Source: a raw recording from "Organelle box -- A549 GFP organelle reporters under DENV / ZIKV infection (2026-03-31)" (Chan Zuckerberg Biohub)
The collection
Live A549 human lung adenocarcinoma cells, each well carrying one GFP-tagged organelle marker, were filmed uninfected or after adding Dengue or Zika virus. For this marker there are 18 uninfected fields (wells A1, B1), 9 Dengue (C1) and 9 Zika (D1). Fields of one well may overlap and are not independent replicates.

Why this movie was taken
It is one field of uninfected control well B1, a baseline for the infected wells; it was not chosen for any event. Left: GFP-tagged SEC61B, marking the endoplasmic reticulum, as a maximum projection that may not span the whole cell depth. Right: label-free phase of the same field, one plane, reconstructed from brightfield. The archive's predicted nucleus and membrane channels are not shown. Spinning-disk confocal, 0.352 µm per pixel. Only 4 frames, at 0, 6, 12 and 18 h after the first frame, so cells can move, divide or detach unseen between them. Contrast is fixed across the listed movies with this marker, gamma is 0.7, and the brightest parts can saturate. Bleaching, drift and focus are uncorrected.

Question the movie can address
In uninfected cells, what do the SEC61B signal, cell shape and cell coverage look like at each time point, and do they change over 18 h?

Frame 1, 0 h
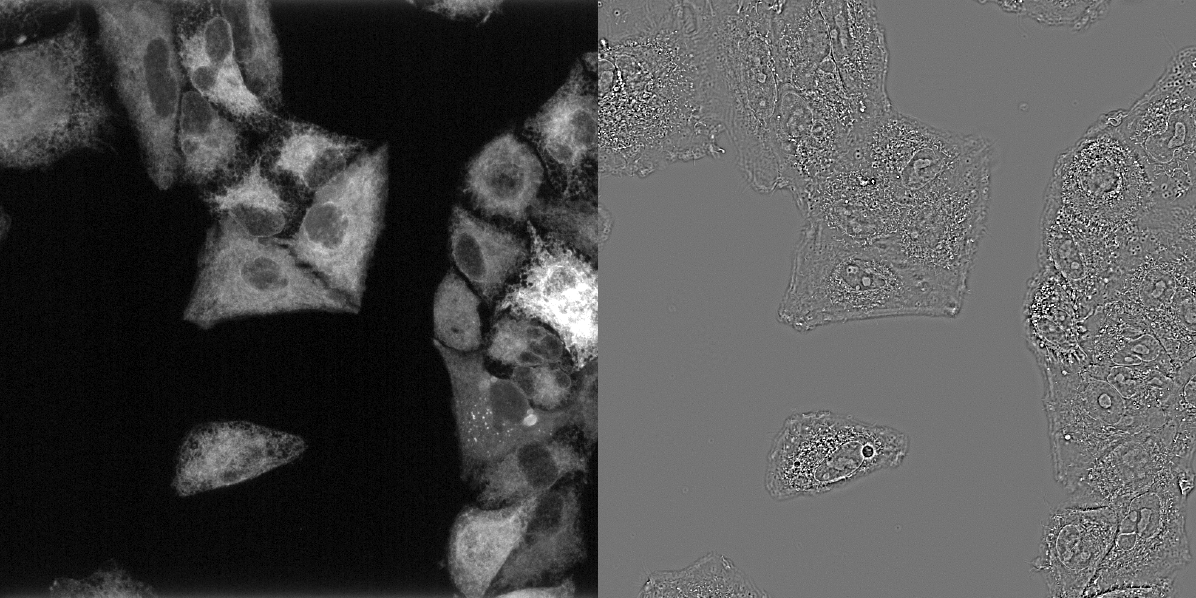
These A549 cells, an epithelial lung cancer line, are being followed as an uninfected baseline for the ER, the membrane network that Dengue and Zika are known from other work to remodel into replication sites. SEC61B is a small tail-anchored subunit of the Sec61 translocon, the channel through which new secretory and membrane proteins enter the ER. Its GFP tag therefore outlines the ER and the continuous nuclear envelope, and the four time points test whether that network, cell shape and coverage change without virus.

At 0 h the cells are attached and spread in cohesive islands, with one solitary cell; bare substrate takes up about half the field, so there is room to migrate and proliferate. ER packs densely around the nuclei, which exclude SEC61B and often carry a thin envelope rim, and it thins to a lacy network toward the edges. In the central island, dark gaps separate the ER of neighbours where phase shows continuous cytoplasm, so ER-poor margins, not bare substrate, lie between them. SEC61B level varies widely: one cell in the large island, cut by the field edge, is bright enough to saturate in part, probably through higher tag expression, and a dimmer neighbour holds bright puncta of unknown identity. Such heterogeneity, present without virus, cannot by itself be taken as infection. I see no clear mitotic figure, but one compact cell at that island's free edge has even SEC61B with hardly any nuclear gap, so it may be about to divide or have just divided, or may simply be thick.

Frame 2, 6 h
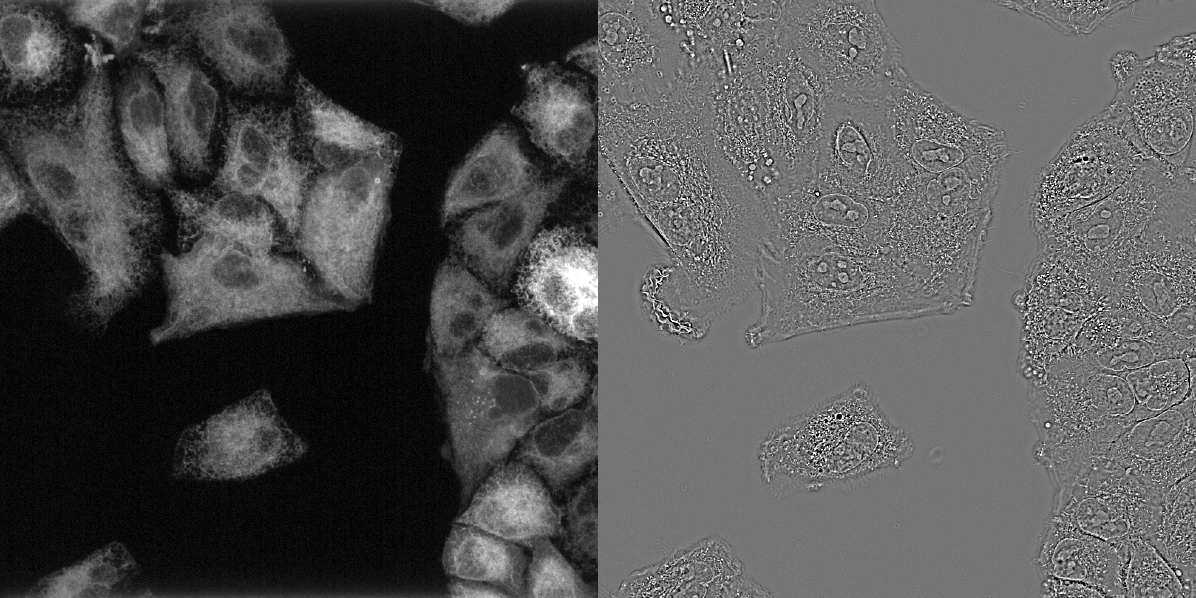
The cells are migrating and reshaping while their ER keeps its baseline organization, and they now cover roughly 60% of the field, up from about half. The largest change is in the upper-left group, where cell body now fills much of the gap beside the central island and reaches about 60 µm beyond the group's 0 h edge. It ends in a textured, curved margin in phase, probably an actin-driven protrusion, where SEC61B is only faint. Either the ER trails the advancing edge, as in other migrating cells, or that thin margin simply holds little of it. I cannot tell from a 6 h gap which of the original cells moved there.

The lowest cell of the central island has drawn its free corner out into a narrow point, and the solitary cell has changed from tapered to polygonal without leaving its place. The compact cell at the right island's edge has probably spread, since the cell there now shows a clear nuclear gap in its ER. ER still packs around nuclei with envelope rims and opens into a lacy periphery. What is probably the same very bright cell remains at the field edge, which cuts it off, so its true shape is unknown; its dimmer neighbour's brightest spot is gone, leaving fainter puncta. No clear mitotic figure is visible, though a division could have been missed.

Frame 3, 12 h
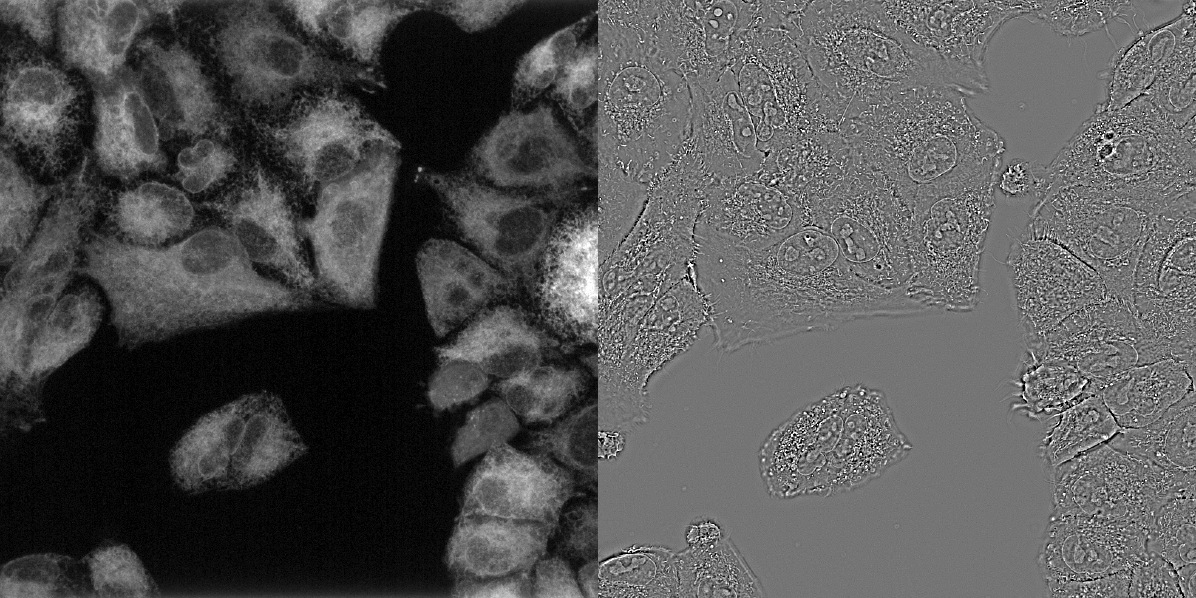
The cells are probably dividing as well as migrating, and they now cover a little over 70% of the field. The solitary cell, which showed one clear nucleus at 6 h, now encloses at least two nuclear profiles pressed side by side: a bright envelope line runs between them and dense ER lies on either side, with ER-poor clefts at the ends of the pair. One of the pair is itself bilobed or double. Its footprint has also grown from about 1,150 µm² at 0 h to nearly 1,600 µm². This fits daughters that have not separated or that overlap, though a multinucleate cell is possible. At the free edge of the large island, two compact, evenly labelled cells sit where the dim punctate cell had been. One bears spiky retraction fibres in phase, so they are probably its daughters re-spreading, but partial detachment of other cells could look similar.

The lowest cell of the central island has exchanged its narrow point for a broad, ragged front and now adjoins the left group, whose curved protrusion is gone. Cells above have narrowed the upper gap. One small ER territory surrounds a lobed nucleus, perhaps the cell with the two-part nucleus at 6 h. Elsewhere perinuclear ER, envelope rims and lacy edges persist, so the ER keeps its baseline organization.

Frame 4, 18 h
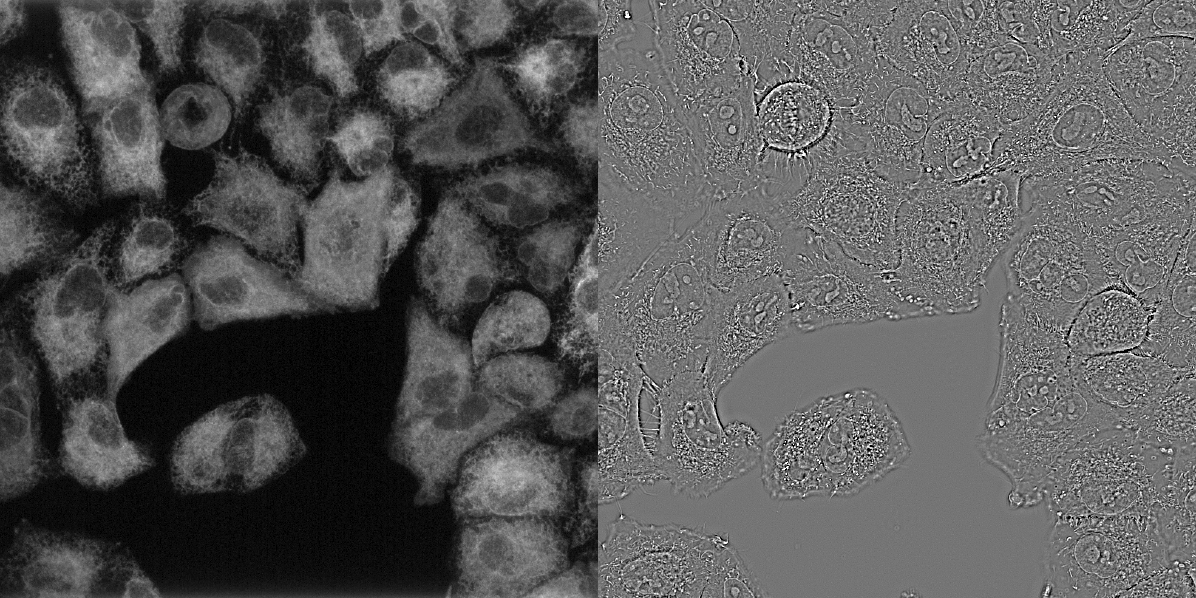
The cells are still proliferating and closing bare substrate, now covering over 80% of the field, and one is clearly in mitosis. In the upper-left sheet a cell has rounded up on short retraction fibres, with a bar of probably aligned chromosomes in phase, which suggests metaphase. Its SEC61B forms a broad ring around an irregular dark centre with no envelope rim, fitting nuclear envelope breakdown and the spindle's known exclusion zone, which is free of ER (PMC10336565).

The central and right islands now meet above, leaving a narrow notch. The central and left cells share a smooth concave edge, perhaps under actin tension, since epithelial cells prefer purse-string contraction at concave gap edges (PMC12527913). Where the compact cells sat at the right island's edge, spread cells now occupy the margin, supporting re-spreading. Another compact, evenly labelled cell nearby may be entering or leaving mitosis.

The solitary cell is no longer alone: a ruffled protrusion from the left group touches it in phase, while the ER of both stops several micrometres short of the contact. It holds two dense ER masses on either side of a central nuclear region, with a smaller nuclear profile in one of them. Its single outline does not settle whether it is multinucleate or two overlapping daughters, because many borders between neighbours are also invisible in phase here. The near-saturating signal is largely gone from the right edge; that cell may have left the field. Interphase ER otherwise keeps its baseline organization.

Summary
SEC61B, a subunit of the translocon through which new proteins enter the ER, outlines the ER and nuclear envelope of A549 cells as they fill free substrate. At 0 h the cells form islands around wide bare areas, with ER dense around nuclei and lacy toward the edges. By 6 h the upper-left group has advanced about 60 µm into the gap beside the central island behind an ER-poor protrusion. By 12 h that protrusion is gone, the groups adjoin, and two compact cells at the right island's edge suggest a recent division. The solitary cell then appears to hold at least two nuclei. By 18 h the islands meet above, a protrusion from the left group has reached the solitary cell, and one rounded cell is probably in metaphase, its ER forming a ring around the spindle region without an envelope rim. Migration and probably division, with possible entry from outside the field, close the space, while interphase ER keeps its organization. Individual cells mostly cannot be traced across the 6 h gaps.

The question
For this one field the movie answers it. All four frames show perinuclear ER, envelope rims and a lacy periphery, with signal varying widely between cells. There is no clear field-wide change: median SEC61B within the cell-covered area falls only about 6% over 18 h, and detectable ER fills a steady 90 to 92% of that area. The very bright cell is present at 0, 6 and 12 h and largely gone at 18 h, so loss of saturated signal reflects mainly one cell at the field edge. Shapes change: edges protrude and retract, and one cell is rounded in mitosis at 18 h. Coverage rises steadily, from about 50% at 0 h to 62, 72 and 83%, gaining 10 to 12 percentage points in each interval. Two other uninfected fields, one from this well and one from well A1, rise similarly, from about 45% to 80 to 84%. Saturation, projection depth and uncorrected bleaching or focus limit intensity comparisons. Infected wells must be compared at similar density.

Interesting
1. The solitary cell appears to have one nucleus at 6 h and at least two nuclear profiles at 12 and 18 h, with its ER split into two masses inside one visible outline. Its footprint grows from about 1,150 to 1,600 µm². This could mean overlapping daughters, failed cytokinesis, late abscission or earlier hidden nuclei. I am moderately confident in more than one nucleus at 12 h, less in the cause. Imaging every 10 minutes with DNA and membrane markers would decide.

2. ER stops short of many cell margins: between neighbours, at the 6 h protrusion, and where the solitary cell and its neighbour touch at 18 h. Actin-rich cortex may exclude ER, or thin edges may give too little signal. The gap is clear, its cause uncertain. Co-imaging actin, microtubules and a membrane dye in full z-stacks would test this.

3. SEC61B level differs strongly between neighbours, and the brightest cell shows the same dense centre and lacy edge as dimmer cells. High tag expression might still strain the ER without changing its visible layout. Confidence is low, since saturation hides its centre and the field edge cuts it off in every frame where it is clearly seen. An ER-stress reporter, compared across sorted expression levels, would test this.

